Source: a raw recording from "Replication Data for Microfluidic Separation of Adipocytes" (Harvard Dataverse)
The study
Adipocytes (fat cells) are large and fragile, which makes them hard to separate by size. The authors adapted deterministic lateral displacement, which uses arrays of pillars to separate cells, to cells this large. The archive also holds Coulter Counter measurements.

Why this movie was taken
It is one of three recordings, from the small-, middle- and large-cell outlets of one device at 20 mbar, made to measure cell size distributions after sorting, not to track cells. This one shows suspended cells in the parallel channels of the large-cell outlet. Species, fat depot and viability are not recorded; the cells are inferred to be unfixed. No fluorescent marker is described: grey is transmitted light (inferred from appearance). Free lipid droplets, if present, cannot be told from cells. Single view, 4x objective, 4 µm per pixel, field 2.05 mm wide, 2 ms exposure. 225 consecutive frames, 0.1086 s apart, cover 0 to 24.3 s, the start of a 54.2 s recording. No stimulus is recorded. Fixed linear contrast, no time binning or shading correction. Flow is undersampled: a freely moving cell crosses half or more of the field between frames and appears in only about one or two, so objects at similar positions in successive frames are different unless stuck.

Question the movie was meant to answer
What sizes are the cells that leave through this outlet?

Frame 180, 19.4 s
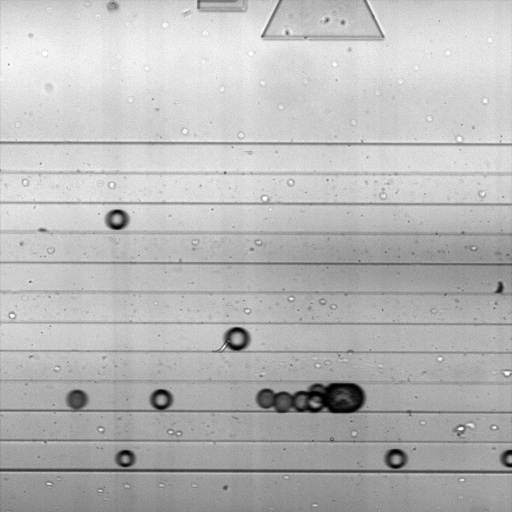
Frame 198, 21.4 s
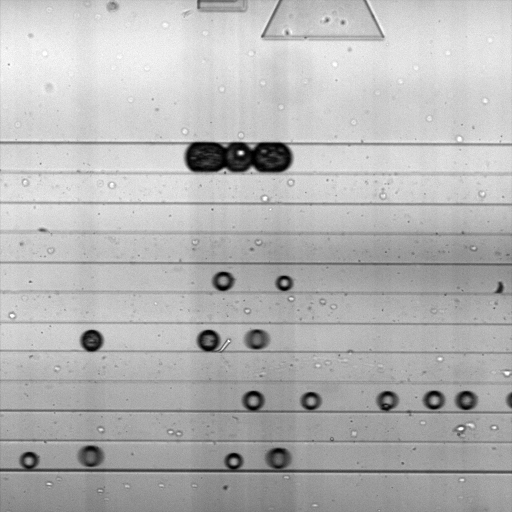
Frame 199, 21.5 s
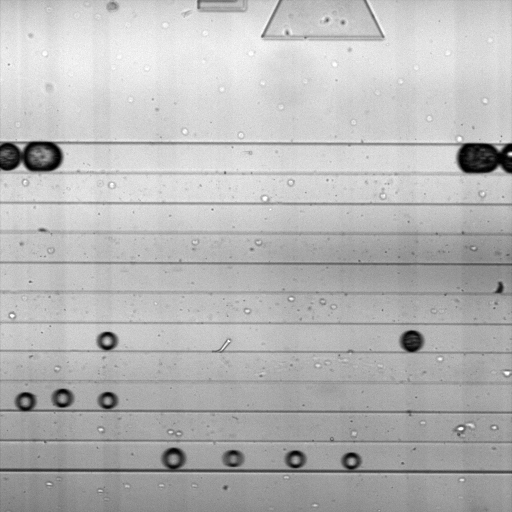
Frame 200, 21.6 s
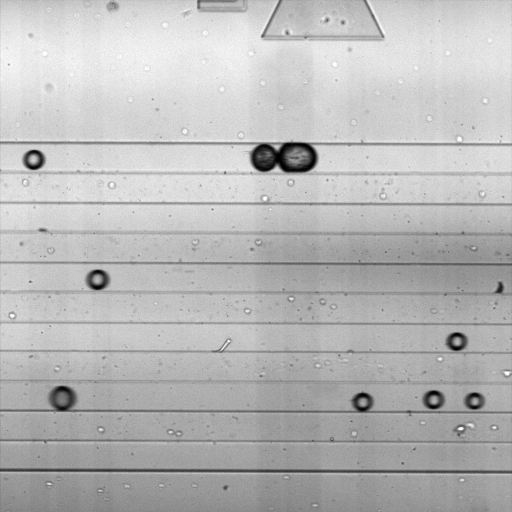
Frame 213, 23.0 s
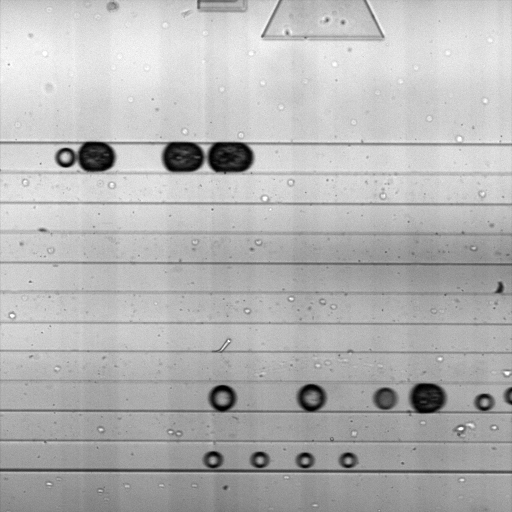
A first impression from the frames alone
Some trains of smaller cells travel at nearly even spacing. Seen: several sixth-channel trains have nearly equal centre spacings. Read roughly from the contact sheets, they are about 130-165 µm at 16.6 s, 225-250 µm at 21.5 s, 140-175 µm at 22.1 s and 175-185 µm at 23.0 s. Random arrivals should give much more uneven gaps. The spacing differs between trains, so one fixed hydrodynamic spacing explains it poorly. Inference: the pillar array or channel entrance may release probable adipocytes at regular intervals, or trains may form at one spacing and stretch. Other trains are irregular (sixth channel at 9.5 s, fifth at 21.4 s), so chance selection is a real risk. The notes treat arrivals as random counts and do not test gap order.

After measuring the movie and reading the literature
Fat-cell files evenly spaced slightly beyond chance
Short files of fat cells leaving the sorter are nearly evenly spaced in 5 of 63 testable views of one channel, which is suggestive on its own, and in 30 of 343 views of the middle outlet where about 10 to 19 are expected by chance; the excess is almost all in cells about two diameters apart, and its cause is untested.

First, the limits. The tests that would settle the cause, filming the channel entrance and following files downstream, cannot be run here, and less than half the recording was supplied. In the main movie as a whole the evenness is not distinguishable from chance: 6 of 154 scorable frames hold an even file, 3.1 to 5.4 expected, P 0.08 to 0.47.

What is seen. Cells in these channels travel nearly in single file. The four files named by the first reader are real, with gaps of 149-167, 224-249, 142-174 and 172-186 µm. In channel 6, 5 of 63 frames with four or more cells hold an even file; 1.2 to 2.1 are expected when inner cells are placed at random without overlap (P 0.005 to 0.05), and 1.4 when observed gaps are drawn in random order (P 0.018). This is suggestive, not secure: six channels were available, channel 5 with the same traffic gave 1 of 59, and one half of the frames gave no excess.

The stronger result is in the middle outlet, where 30 of 343 frames hold an even file against 9.7 to 18.6 expected (P 0.004 or less) and 14.9 under the random-order model (P below 1/400). Three of four channels carry it against random placement, two against the random-order model. The one small-outlet channel tested gave 0 of 35, with 0.5 expected, which is uninformative.

The excess sits at one distance. Middle-outlet files with mean gap 110-200 µm number 22 with 5.5 expected (10.2 at the widest exclusion); outside that range, 8 with 7.7 expected. Neighbouring cells there also prefer 125-200 µm, roughly two diameters. So a preferred distance explains most of it, but not all: the random-order model includes that preference and still falls short, and in channel 6 the preference is weak.

The spacing is not rigid. Gaps in 185 tracked pairs changed by a median 33 µm per frame; 1 of 6 followed files stayed even, though the file in frames 153-154 also did. Convergence of gaps is equal with time reversed, so attraction is not shown.

Could the data handling produce it? Single-view projection hides depth, so cells at different heights can look in line, but this would not favour one gap. There is no time binning; exposure is short. Double views were a real risk and are now removed. Watershed splitting could misplace touching cells, but not gaps of two diameters. The excerpt limits power, and the reader's choice of files inflates their impression.

Untested: why the distance is preferred, and any role for pillars, inertia or size. Regular trains are known in inertial flow (PMC7918237, opened), so this is at most a new case of a known kind, claimed only for channel 6, weakly, and the middle outlet.

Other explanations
1. Chance and picking of good files. Seen for it: main movie pooled P 0.08-0.47, one half of the frames null, channel 5 null, six-channel correction. Against: middle outlet repeats. Probability 0.4 for the main-movie files, 0.1 for the middle outlet.
2. Periodic release by pillars or entrance. Test needed: film the entrance at high frame rate; cannot be run. Against, indirectly: spacing differs twofold between files; no clear harmonic series in channel 6. Probability 0.05.
3. Inertial trains locked at a stable spacing. Test needed: follow files far downstream; cannot be run. Against: most gaps change within a frame; apparent convergence on about 150 µm also appears with time reversed, so attraction is not shown; estimated Re about 1.5 (width 120 µm, water assumed, depth unknown). Probability 0.1.
4. Queue forming or stretching by size. Smaller cells lead in channel 6 (20 files, rho -0.42, P 0.001), middle ch3 (40, -0.29) and ch4 (79, -0.32). Not in main ch5 (14, -0.07), middle ch1 (20, +0.18), middle ch2 (6, -0.28, P 0.31); reversed in main ch1 (7, +0.57). Size and speed are linked in main ch5 (rho 0.51) and middle ch3 (0.44), weakly ch2 (0.30), not in channel 6 (0.11). Exploratory, uncorrected. Probability 0.15 as the cause.
5. Image artefact: see full report; probability 0.03.

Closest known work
Nearest: PMC7918237 (opened, passages). Same: particles in microchannels forming trains, defined there as three or more with regular spacing. Differs: uniform rigid beads in square channels, Re 5-280; it cites Gao et al. as seeing no trains below Re 5 (that paper was not opened).
PMC10807000 (opened, passages): simulated soft pairs at Re 10, axial distance converges to an equilibrium. Differs: simulation, higher Re.
PMC9796797 (opened, passages): viscoelastic ordering, surface gaps 4-5 diameters. Differs: elastic liquid, wider spacing.
PMC6021949 (opened, passages): review; passages concern inertial ordering only.
PMC10725893 (opened, passages): DLD sorting of marrow adipocytes; passages found say nothing of spacing.
Left as new: only that mixed-size fat cells in these outlets show a short-range spacing preference at an estimated low Re.

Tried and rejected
Homogeneous Poisson null (12): replaced, as it ignores local rate. Run-level counts (13, 19) counted the file in frames 153 and 154 twice (6 of 93 runs); replaced by once-per-file counts (34, 35). First tracking (19) suggested restoring gaps; the time-reversed check removed that reading (26). A check crashed part-way and was redone. Upstream of the middle-outlet opening alone the excess remains, 22 of 132, 6.0 expected (34), so the opening does not create it. Gap change did not correlate with size difference in tracked pairs (rho 0.07, P 0.32; 26). Not run: the full 54.2 s (24.3 s supplied), entrance filming, higher frame rate.

